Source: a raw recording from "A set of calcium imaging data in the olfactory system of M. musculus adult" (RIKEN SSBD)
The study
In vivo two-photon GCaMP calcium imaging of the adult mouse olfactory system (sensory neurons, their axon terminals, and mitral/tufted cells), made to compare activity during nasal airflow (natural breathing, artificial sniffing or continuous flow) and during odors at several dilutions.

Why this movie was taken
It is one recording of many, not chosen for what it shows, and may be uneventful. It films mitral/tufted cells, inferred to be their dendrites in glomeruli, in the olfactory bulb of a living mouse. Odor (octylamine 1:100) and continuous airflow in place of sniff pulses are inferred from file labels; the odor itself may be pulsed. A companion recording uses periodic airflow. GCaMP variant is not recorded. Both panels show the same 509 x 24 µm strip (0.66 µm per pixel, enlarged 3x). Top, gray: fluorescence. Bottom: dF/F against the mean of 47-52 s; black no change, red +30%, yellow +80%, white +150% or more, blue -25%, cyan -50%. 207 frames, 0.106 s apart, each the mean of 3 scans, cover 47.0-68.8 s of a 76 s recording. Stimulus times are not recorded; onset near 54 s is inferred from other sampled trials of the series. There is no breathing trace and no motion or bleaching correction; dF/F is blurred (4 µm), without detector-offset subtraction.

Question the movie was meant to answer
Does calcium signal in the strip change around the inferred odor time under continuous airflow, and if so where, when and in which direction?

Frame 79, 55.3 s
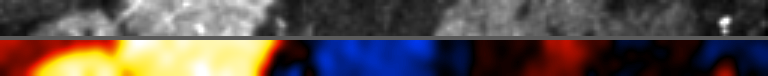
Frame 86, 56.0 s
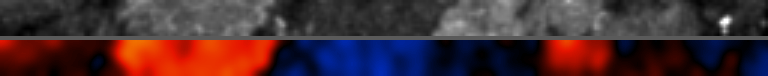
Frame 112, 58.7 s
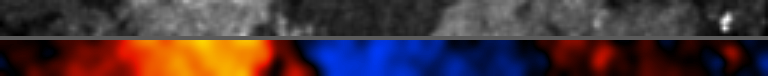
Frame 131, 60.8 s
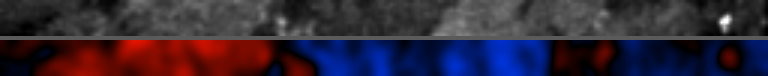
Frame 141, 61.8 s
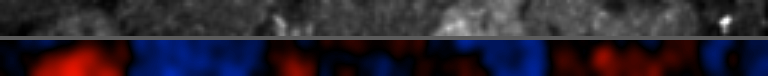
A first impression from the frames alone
A cell-sized spot stays active through the odor period while the tufts on both sides pulse. Seen: a compact spot stays raised in sampled frames at 56.3, 56.9, 58.1, 58.7, 59.4, 60.0, 60.7, 60.8, 61.3 and 61.8 s, including frames where the tissue on both sides is at or below reference. The raw image shows a small curved bright outline there that is hard to see before the odor. It fades into the surroundings by about 61.9-62.6 s. The notes do not describe it. Inference: its size, its place at a glomerular border and its sustained time course suit a juxtaglomerular cell body (external tufted, periglomerular or short-axon) that integrates the pulses instead of following them. If it is an interneuron, it is a candidate source of the tonic inhibition proposed elsewhere in the strip. The marker is expected in mitral/tufted cells, so a tufted soma is the simplest identity. A small focal shift bringing a static cell into focus is the main alternative.

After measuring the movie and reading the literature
Cell-sized bulb spot pulses on a raised level
In four of four recordings of one field, a roughly 10-micrometre spot in a mouse smell centre stays brighter between odor pulses than its neighbour, yet it also pulses in step with that neighbour; only in the two steady-airflow recordings does the glow outlast the odor by about two seconds.

What cannot be settled comes first. There is no z-stack, cell marker, spike record, stimulus trace or odor-free control, so what this structure is, and why its calcium stays raised, are untested.

What is seen: at the left border of the first-activated tuft lies a faint curved outline, about 9 x 12 µm, that lights up during the odor in 4 of 4 trials of one field. Using an outline drawn from another trial, all 28 of 28 mid-odor troughs lie above the pre-odor mean; the adjacent tuft manages 1 of 28. Under the stricter pre-odor 95th percentile the continuous trials give 14 of 14, but the periodic trials only 8 of 14. The first reader's observation stands. A focus shift does not explain it: the static spot does not follow it.

The inference needs narrowing. The spot does not ignore the pulses. It follows them at about 1.67 Hz, with amplitude about half its mean, within about 20 ms of the right tuft in all four trials; sparse stills hid this. In the main movie the tuft starts at 1.15 and declines to about 0.4, undershooting to about -0.15, while the spot starts at 0.61, climbs to about 1.3 and falls only to about 0.3-0.5. The smaller first pulse holds in 4 of 4 trials as dF/F but in 2 of 4 in absolute brightness, so late recruitment is not claimed.

After the pulses, continuous trials keep a tail of +0.46 to +0.49 at 60.8-62.3 s that reaches the tuft's own level about 2 s later; periodic trials show +0.19 and then fall below baseline.

Subtracting the largest plausible spill-over leaves +0.63 to +0.69, still pulsed. Yet slow decay may do most of the work: adding a 2-3 s filtered copy of the tuft's trace lifts explained variance from 26-51% to 67-88%. That fits slow somatic calcium, slow indicator or real integration alike. Nor is the raised floor special to this spot: regions further left have floors as high and larger tails.

The simplest identity is a tufted cell body or thick dendrite co-driven with the right tuft, inferred from label, size, border and phase. A tonic-inhibition role is untested.

PMC6597857 already shows that cells of one glomerulus differ in timing and duration; PMC8059884 shows adapting, facilitating and tonic drive at glomeruli. What remains is one repeated single-structure example. The source paper could not be read.

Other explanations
(1) Slow indicator decay or soma buffering: about 55% as main source of the raised floor; compatible with the explanation above. FOR: the filter model and a fitted tail of 1.4-2.1 s. AGAINST as sole cause: at tau of about 1.4 s, 0.6 s should leave about 65% of the peak; troughs are about 25-45% in the main trial (arithmetic); mixed neuropil could reconcile this.
(2) Focus shift exposing a static cell: under 5%. FOR: 0.5 µm drift. AGAINST; fast modulation; 4 of 4 repeats.
(3) Spill-over alone from the neighbours: under 5%. AGAINST: a check bound; the tuft's troughs lie below baseline, the narrow domain is out of phase by 220-260 ms.
(4) Dendrite bundle from another small module: about 20%. FOR: curved form.
(5) Interneuron giving tonic inhibition: about 7%. FOR: border position. AGAINST: expected M/T label. Inhibition is untested.
(6) Display processing: under 5% for the effect, but likely for exact sizes. See tried_and_rejected.

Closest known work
Nearest opened: PMC6597857 (passages). Same: individual tufted and periglomerular somata of one glomerulus differ in time to peak and duration in vivo; prolonged excitation may set tonic excitability. Different: single inhalations at 0.25 Hz. Left as new: one border structure compared with its tuft pulse by pulse.
PMC8059884 (passages): adapting, facilitating, tonic and slowly returning glutamate drive to M/T dendrites over repeated inhalations; whole glomeruli, not a cell.
PMC3578271 (passages): responding juxtaglomerular cells mostly within 20 µm of their glomerulus, a few ON cells beside inhibited glomeruli; no tonic-versus-pulsed comparison.
PMC3607817: not available. PMC7378796, PMC3610170: search abstracts only.

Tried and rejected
Rejected: focus or motion; noise (null maximum z 1.2); spill-over alone; a tonic, non-following cell; selection bias of the mask (cross-trial masks).
Averaging, projection, display: frames are means of 3 scans, which can slightly flatten 0.6 s pulses but not raise their mean, and affect spot and tuft alike. The panel is smoothed, 8-bit and gamma 0.8; without inverting gamma the floor is still +0.32 against -0.12 in the main movie. Unknown display offset and unsubtracted detector offset leave dF/F sizes uncertain. The view is one optical strip, so depth mixing remains.
Went against me: my first draft stretched the 2 s tail to 4 of 4 trials; it is 2 of 4. Periodic trials: 60.8-62.3 s only 1.1 SD, and below baseline later. Compact-site scan: highest in the main and continuous repeat, but several larger sites in both periodic trials. Spot pixels reach 255 in the periodic movies. Big-tuft exponential fit was not usable.

